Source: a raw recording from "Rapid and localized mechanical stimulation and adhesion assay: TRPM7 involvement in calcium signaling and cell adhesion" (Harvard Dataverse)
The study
The authors vibrate the gel beside cultured human umbilical vein endothelial cells (HUVECs) with a glass probe and record intracellular calcium. One series varies the gel coating; the other compares siRNA against the ion channel TRPM7 with non-targeting siRNA.

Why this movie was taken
It is one of many recordings in the siRNA series, here with non-targeting control siRNA given 2 days earlier. Cells sit on fibronectin-coated polyacrylamide gel (about 20 kPa) at 37 C and express the Cameleon calcium sensor. Left: DIC. Right: same field, YPet/ECFP ratio (higher = more calcium), log colours: blue 1.5 or less, cyan 2.0, green 2.7, yellow 3.7, red 5 or more; brightness follows sensor fluorescence, and colour in dim areas is unreliable. 40x widefield, about 0.4 µm per pixel (inferred). There are 25 unevenly spaced frames: 1-6 every 30 s (0-150 s), 7-17 every 6-8 s (266-333 s), then every 30 s to 573 s. The stimulus falls in the unfilmed gap between frames 6 and 7; the brief vibration (about 207 Hz) is not filmed and probe position is not logged. Channels were smoothed and background-subtracted; no bleach or drift correction.

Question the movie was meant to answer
Does the calcium ratio differ before and after the stimulus, and if so where and when?

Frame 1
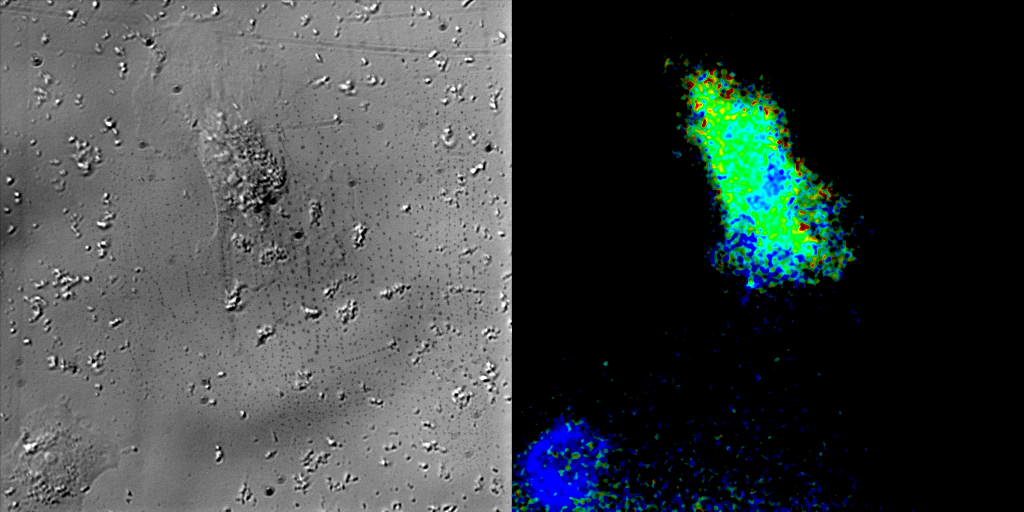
The sensor-bearing endothelial cell is at rest before the stimulus, gripping fibronectin on a soft gel. Integrins normally bind that fibronectin and link it to contractile actin, so strain in the gel can reach the cell's membrane and cytoskeleton. Endothelial cells keep cytosolic calcium near 100 nM by pumping it out and into the ER; opening membrane channels or IP3 receptors lets it rise within seconds. Cameleon reports this because calcium-bound calmodulin folds and brings ECFP close to YPet, raising the ratio. TRPM7, a calcium- and magnesium-permeable channel fused to a kinase, is one candidate entry route; the non-targeting siRNA should leave it in place, so this cell tests the normal response to vibration.

The main cell is elongated, with a thick granular centre and thin, flat margins. Its ratio is mostly about 2 to 2.7, with no wave or discrete hotspot I would trust. A lower patch overlies the vesicle-rich part of the granular centre, perhaps reflecting organelles or autofluorescence rather than less calcium; the nucleus is a less likely cause, since in brighter cells of this series a central oval, probably the nucleus, reads higher than the cytoplasm. The speckled extremes at the edges come from sparse sensor in thin cytoplasm. The neighbour reads 1.5 or less, but probably expresses too little sensor to compare. One frame cannot show whether this baseline is steady.

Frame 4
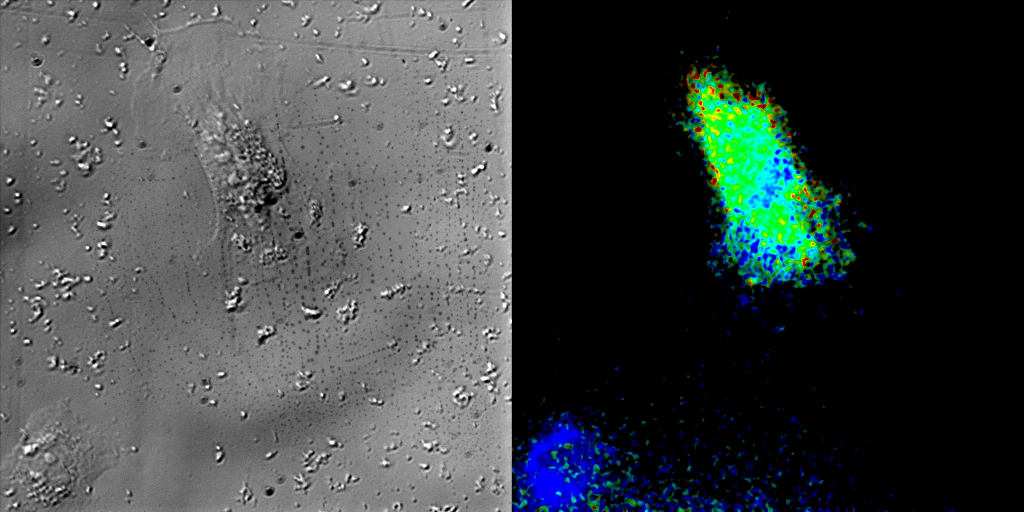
The endothelial cell is holding its resting calcium steady while its edge slowly remodels. Across four pre-stimulus samples, spanning about 90 s by the recording schedule, its well-labelled body stays mostly between 2 and 2.7, with no rise or spreading wave. Leak into the cytosol is therefore probably matched by pumping into the ER and out of the cell. Sampling every 30 s could still miss a brief calcium spike.

The lower-ratio patch over the granular centre persists in the same place. Since free calcium would normally even out by diffusion within seconds, this favours a structural or optical cause over a local calcium deficit. The high spots at the thin edges change position between frames, as expected from noise where sensor is sparse.

In DIC the thin lower margin is already drawing in by about 1-2 µm, and a particle beside it moves the same way while debris further out stays put. The lower end therefore seems to be slowly retracting at resting calcium. At the upper end a thin rim becomes more sharply outlined, more than focus alone would give, so actin is probably lifting it into a small ruffle. The ratio shows no trustworthy matching change. The neighbour also stays at 1.5 or less.

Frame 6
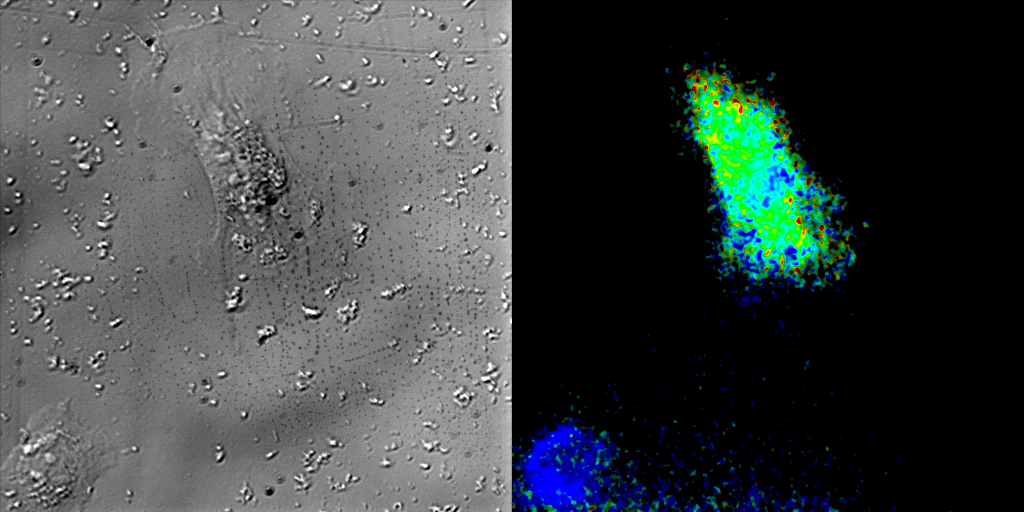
The endothelial cell is still at calcium rest, and this sixth sample, about 150 s by the recording schedule, completes its pre-stimulus baseline. The well-labelled cytoplasm again reads mostly 2 to 2.7, and its average stays near 2.4, varying by only about 1% across the six samples. No front crosses the cell, so calcium entry and removal probably remain balanced. A slow leak-and-pump steady state fits better than regular slow oscillations, although brief transients between samples remain possible.

The lower-ratio patch over the granular centre persists but is more broken up, within the frame-to-frame flicker, so I would not read it as local calcium recovery.

In DIC the cell keeps its elongated shape, but the thin lower margin has continued to creep inward, by roughly 2-3 µm since the start, and the nearby particle has moved with it. This slow retraction needs no visible calcium rise. Ordinary contractile pull or local loss of adhesion could drive it, and it must be allowed for when judging any later shape change.

The neighbour remains at 1.5 or less. The vibration comes before the next sample, so a convincing response must exceed this baseline across the well-labelled body, not just at the speckled margins.

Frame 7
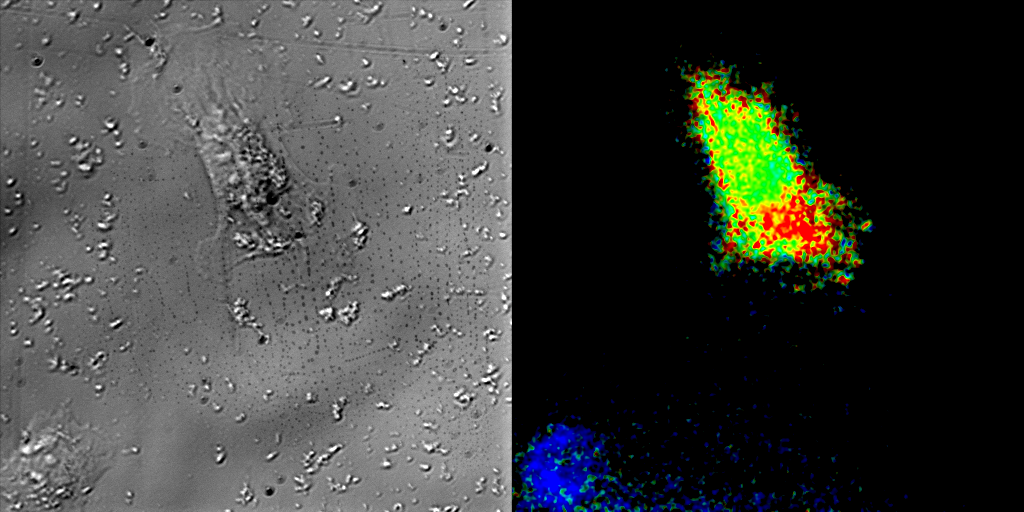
The endothelial cell's calcium is now well above baseline in this first post-stimulus sample, about 266 s by the recording schedule. The lower end, beside the granular centre, averages about 4.6, with a coherent core at the scale's ceiling of 5 or more, while the rest of the body has risen from about 2.4 to about 3. The neighbour shows no rise, but it sits at the bottom of the scale and is a weak control.

Because free calcium spreads and is cleared within seconds, such a steep contrast suggests calcium is still being supplied at the lower end. Stretch-sensitive entry, possibly through TRPM7, local ER release or a small membrane tear could each do this. In earlier work with a similar device, local rises occurred close to the probe, and removing external calcium abolished most responses (PMC3203865). The unfilmed gap hides the onset, so the direction of spread is unknown.

In DIC, debris is rearranged in a swath just beyond the lower end and much less elsewhere, so the probe probably touched the gel there. The lower margin has drawn in by about 7-10 µm, faster than its earlier creep, and now ends in a sharp edge. Mechanical displacement or calcium-driven actomyosin contraction could explain this. The granular centre has risen too but remains relatively low, supporting a structural or optical offset.

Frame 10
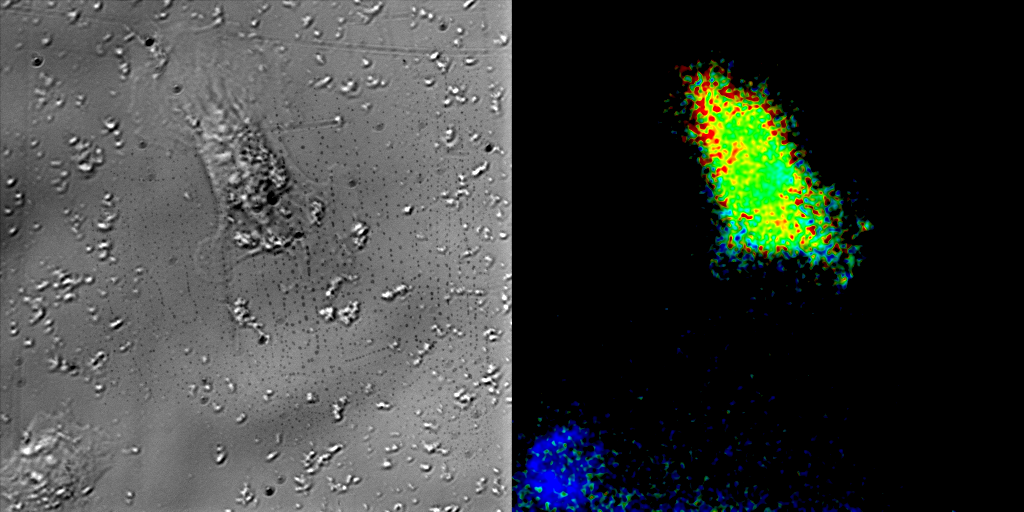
The endothelial cell's local calcium surge is collapsing, leaving a milder elevation across the body. Over about 20 s by the recording schedule, the lower end falls from about 4.6 to about 3.2. Most of that drop comes within the first 6-8 s, so the local supply has probably shut down or weakened sharply, letting diffusion, ER uptake and membrane pumps flatten the gradient. Quick closure of stretch-gated channels or a brief ER release would fit; a lasting membrane tear fits less well, though one that resealed quickly remains possible.

As the lower end falls, the upper body rises slightly, from about 3.1 to 3.3 at its highest 6 s after the first sample, and stays near 3.2; the mid body holds near 3.0-3.1. Calcium spreading from the lower end could contribute, as could modest entry or ER release elsewhere, but no travelling front is visible. The high upper margin has too little sensor to trust.

In DIC the lower margin keeps withdrawing, by another 1.5-2 µm, most of it in the first 6-12 s, and the labelled edge follows. Continuing contraction while calcium is high would fit, as would elastic recoil of an edge already freed from the gel. The granular centre stays relatively low and the neighbour is unchanged.

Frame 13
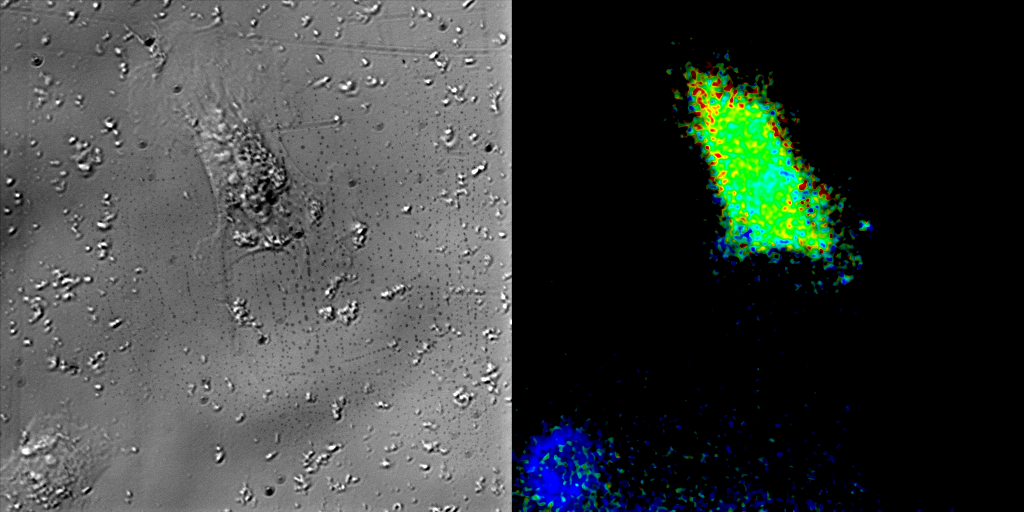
The endothelial cell is now clearing its remaining calcium faster than calcium is supplied. Over about 20 s by the recording schedule, the well-labelled body falls from an average near 3.1 to about 2.7, still clearly above its resting 2.4, with roughly 40% of the rise left to clear. Most of the drop comes within the first 6-8 s and the rest is slower, as expected if ER and plasma-membrane pumps slow as calcium nears rest. A small residual leak or store-operated entry could also delay full recovery.

The lower end and mid body now fall together, with no travelling front, so the cell is probably clearing calcium throughout its cytoplasm rather than mainly redistributing it. This further weakens the case for an open membrane tear, but cannot separate TRPM7 entry from ER release. The granular centre falls too, keeping its low offset.

In DIC the lower margin has almost stopped withdrawing, moving less than about 0.5 µm, so the shape change is settling while calcium is still falling. The neighbour stays at the bottom of the scale, where a small downward shift would be hidden.

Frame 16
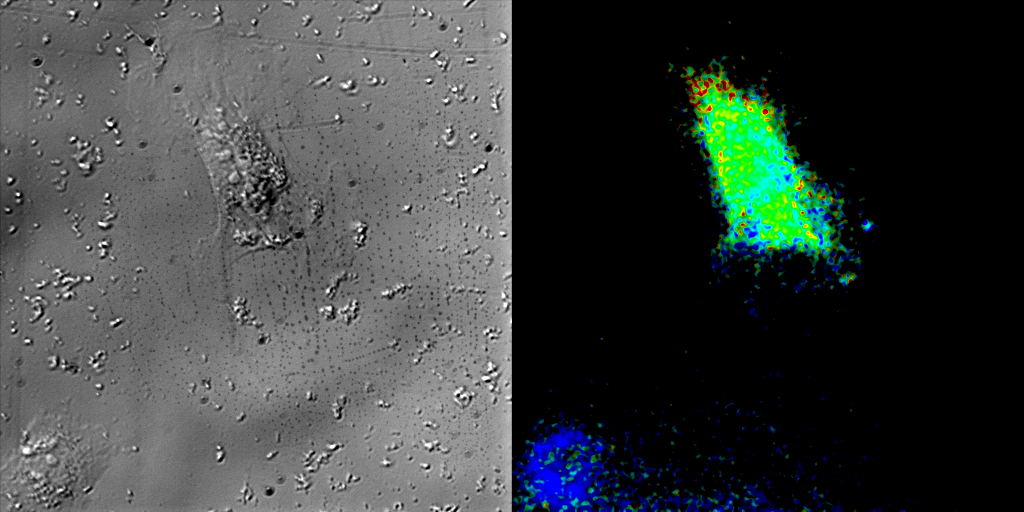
The endothelial cell is still clearing calcium, now along a slower tail. Over about 20 s by the recording schedule, its well-labelled body eases from an average of about 2.7 to about 2.6. That is still above the resting 2.4 by far more than the baseline average varied, with about a fifth of the rise left. Removal therefore still exceeds supply, but only slightly. One decay with a time constant near 40 s describes most of the fall from the first post-stimulus sample, as expected if pumping slows in proportion to the excess calcium. Faster YPet bleaching under this denser sampling could also add to such a small decline.

The lower end, where the surge was strongest, now reads much like the upper body, so no strong local supply remains there. Neither a second spike nor a spreading wave appears, which favours one self-limiting response over repeated ER release, at least so far. A weak store-operated entry while the ER refills could still hide within this residual.

The granular centre keeps its low offset. In DIC the lower margin remains in its withdrawn position with almost no further movement, and the cell has stayed attached without rounding.

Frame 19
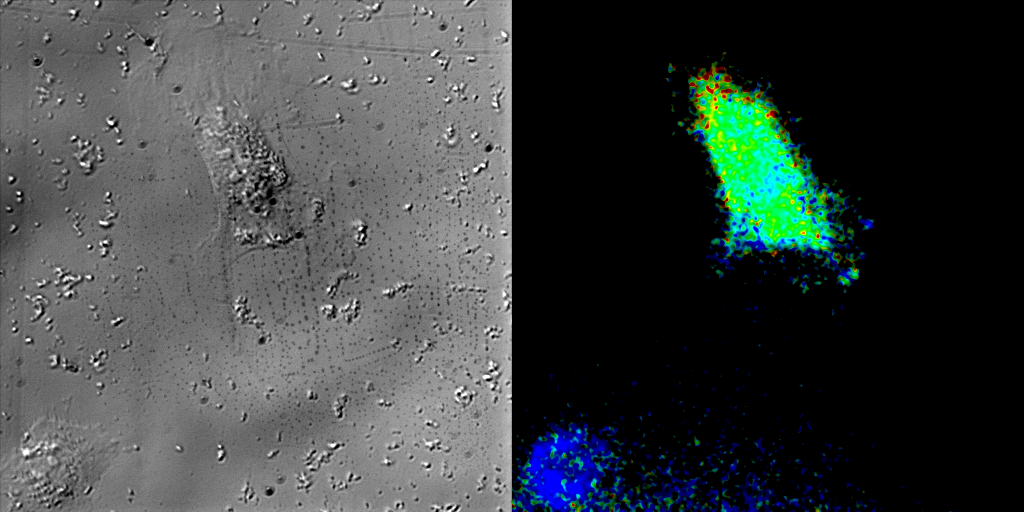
The endothelial cell is finishing its return toward resting calcium, with removal still slightly ahead of leak. Over about 67 s by the recording schedule, its well-labelled body drifts from an average near 2.55 to 2.45, against a resting average of 2.4. The overlap of individual spots with the baseline range hides this, but the body average is still slightly raised, with under a tenth of the rise left. Slow pumping of the last excess calcium could explain the drift, as could gradual YPet bleaching.

The lower end shows no renewed surge, although sampling has returned to 30 s for the latest frames, so a brief spike could be missed. A large, sustained store-operated entry now looks unlikely: either the ER lost little calcium, or it is refilling through an influx small enough to leave only this faint residual. The low offset over the granular centre has survived both the rise and the recovery, which keeps a structural or optical cause most likely.

DIC shows the cell still attached and elongated. The lower margin neither withdraws further nor re-advances, so the earlier retraction has outlasted nearly all of the calcium rise.

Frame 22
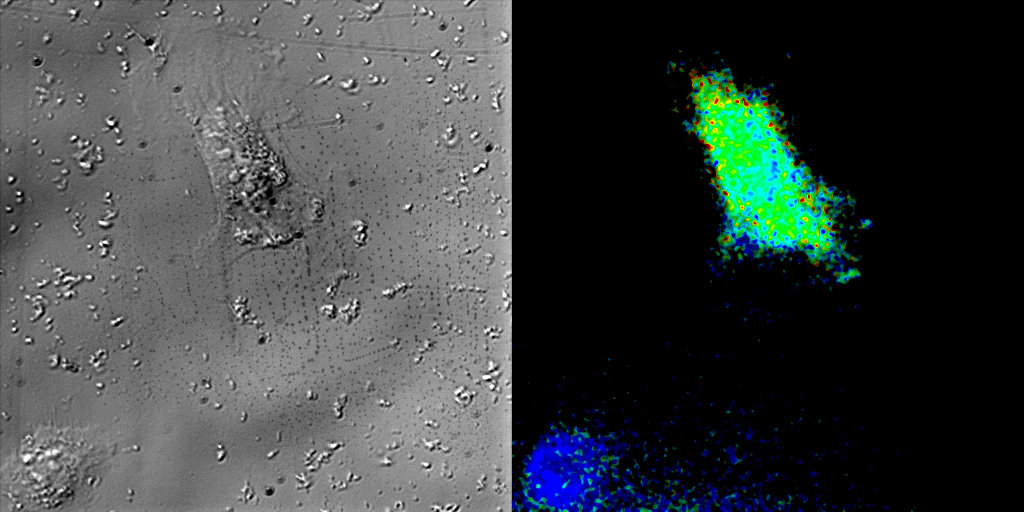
The endothelial cell is holding a nearly steady calcium balance, with no second response. Across the three new samples, spanning about 90 s by the recording schedule, its well-labelled body averages 2.43-2.46, at most a few hundredths above rest, and the small differences between samples are no larger than the flicker. The lower end, where the surge was strongest, remains level with the upper body.

This plateau suggests that the earlier decline reflected calcium clearance more than bleaching, which should have kept pulling the ratio down, although sparser sampling also slows bleaching. More than three minutes after the first post-stimulus sample, whatever raised calcium has left no visible sustained influx. Regular, slow ER-driven oscillations also look less likely, but spikes shorter than the 30 s interval could be missed. A quiet recovered state cannot tell TRPM7 entry from ER release.

The cell is quiet in calcium but not in shape. In DIC, straight fibre-like streaks have become visible across the lower body, probably actin bundles forming or coming under tension, and one stretch of the upper margin begins to show a raised edge. The lower margin stays withdrawn. The neighbour is also pulling back its near margin, leaving fine retraction fibres on the gel.

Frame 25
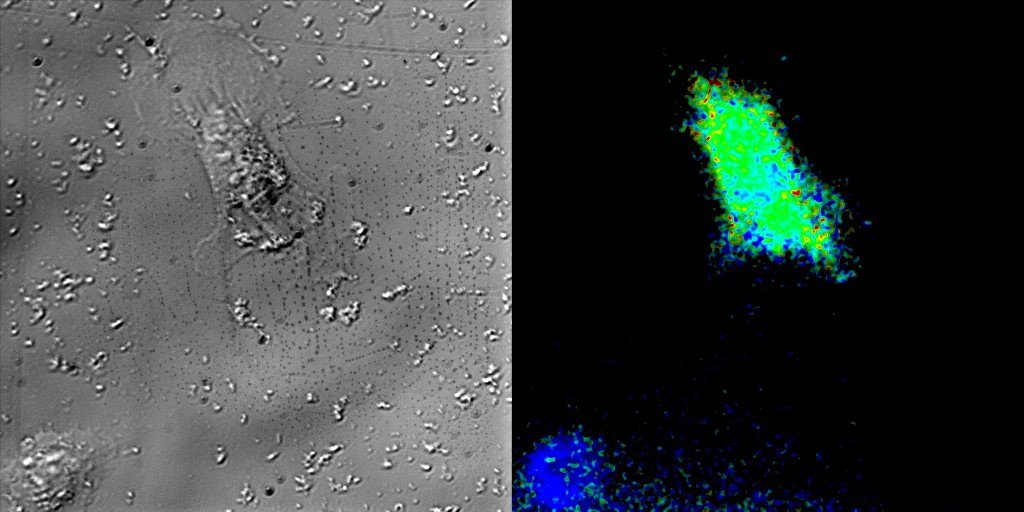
The endothelial cell ends the recording at resting calcium, with entry and removal balanced, while its edge is active. Across the last three samples, spanning about 90 s by the recording schedule, its well-labelled body averages 2.36-2.39, matching its pre-stimulus 2.38. That match makes bleaching an unlikely cause of the earlier decline.

About five minutes after the first post-stimulus sample, the lower end still shows no renewed surge. The whole record therefore fits one self-limiting response, strongest at the lower end. It lost about half its height within 25-30 s of that sample and over 90% by about two minutes, then finished slowly. Its true onset and peak lie in the unfilmed gap, and one cell without a blocker or knockdown cannot show whether TRPM7 entry or ER release supplied the calcium.

In DIC, a raised edge strengthens steadily along one part of the upper margin, well beyond any change in the sharpness of fixed debris, so actin is probably building a ruffle there. Fibre-like streaks stand out more in the lower body. By the last sample the lower margin has crept outward by about 1 µm, with labelled cytoplasm reaching slightly further, so the cell is probably starting to re-spread there.

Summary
Times follow the recording schedule. The endothelial cell holds calcium low by balancing leak against pumping into the ER and out of the cell. The body's average Cameleon ratio stayed at 2.4, within about 1%, from 0 to 150 s. At 266 s, the first sample after the unfilmed vibration, the lower end averaged about 4.6, with its core at the scale's ceiling, and the rest about 3. A local supply was probably still active or only just ending. Within about 20 s the lower end fell to about 3.2 while the upper body rose slightly, from 3.1 to 3.2-3.3. Spread from below could explain that rise, but no front was seen. The body then recovered with a time constant near 40 s: 2.7 at 303 s, 2.55 at 333 s, 2.45 at 393 s and 2.36-2.39 from 513 s, with no second surge.

The lower margin was already creeping inward before the stimulus, by roughly 2-3 µm in 150 s. It drew in about 7-10 µm across the gap, about 2 µm more while calcium was falling, then stayed put until a slight re-advance at the end. The cell remained attached. Distances assume 0.4 µm per pixel.

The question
Largely answered for this cell. The ratio does differ: frames 1-6 give a steady baseline, and frame 7 shows a rise throughout the well-labelled body, far stronger at the lower end. About half the rise is gone by frames 11-12 and over 90% by frame 19; frames 23-25 match baseline, so bleaching did not create the recovery. The lasting shape change cannot easily explain a ratio that recovers. Onset, true peak and starting site are hidden between frames 6 and 7. Debris was rearranged mainly just beyond the lower end, so the probe probably touched the gel there. Five other recordings in the series, two of them with TRPM7 siRNA, also show their strongest early rise toward the lower end of the field. This ties the rise to the stimulus more firmly, though there is no unvibrated control and the neighbour sits at the scale's floor. Nothing here separates TRPM7 entry from ER release. In earlier work with a similar device, removing external calcium abolished most responses, while ER depletion or phospholipase C block left mainly local ones (PMC3203865), which would fit entry near the probe followed by ER release.

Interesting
The lower margin, where calcium was highest, withdrew sharply and stayed back after calcium recovered, leaving a small labelled remnant at its outer corner. Calcium-driven contraction, displacement by the probe, or faster progress of the earlier creep could explain this. I am sure of the withdrawal, unsure of its cause. Film through the stimulus with traction beads, with and without BAPTA or a myosin inhibitor.

Late in the recording the cell remodels at resting calcium: streaks appear in the lower body from about 330 s, a ruffle builds at the upper margin from about 420 s, and the lower margin re-advances by about 1 µm at the end. The sharpness of fixed debris rules out focus as the main cause of the ruffle. Whether vibration triggered any of this is open, because the edges were also moving before it. Image LifeAct and paxillin for longer, with unvibrated cells.

Repeat responses differ between cells. A sister cell in the same dish surged again across its whole body about 4.5 minutes after its first post-stimulus sample, while this one stayed quiet. ER loading or IP3 level could decide this. Image many cells for longer, with and without phospholipase C block.

Local rises also occur in the two TRPM7-siRNA recordings, so TRPM7 may not be needed for the first local entry, though knockdown was not verified in those cells. Compare many cells per group with calcium-free medium.

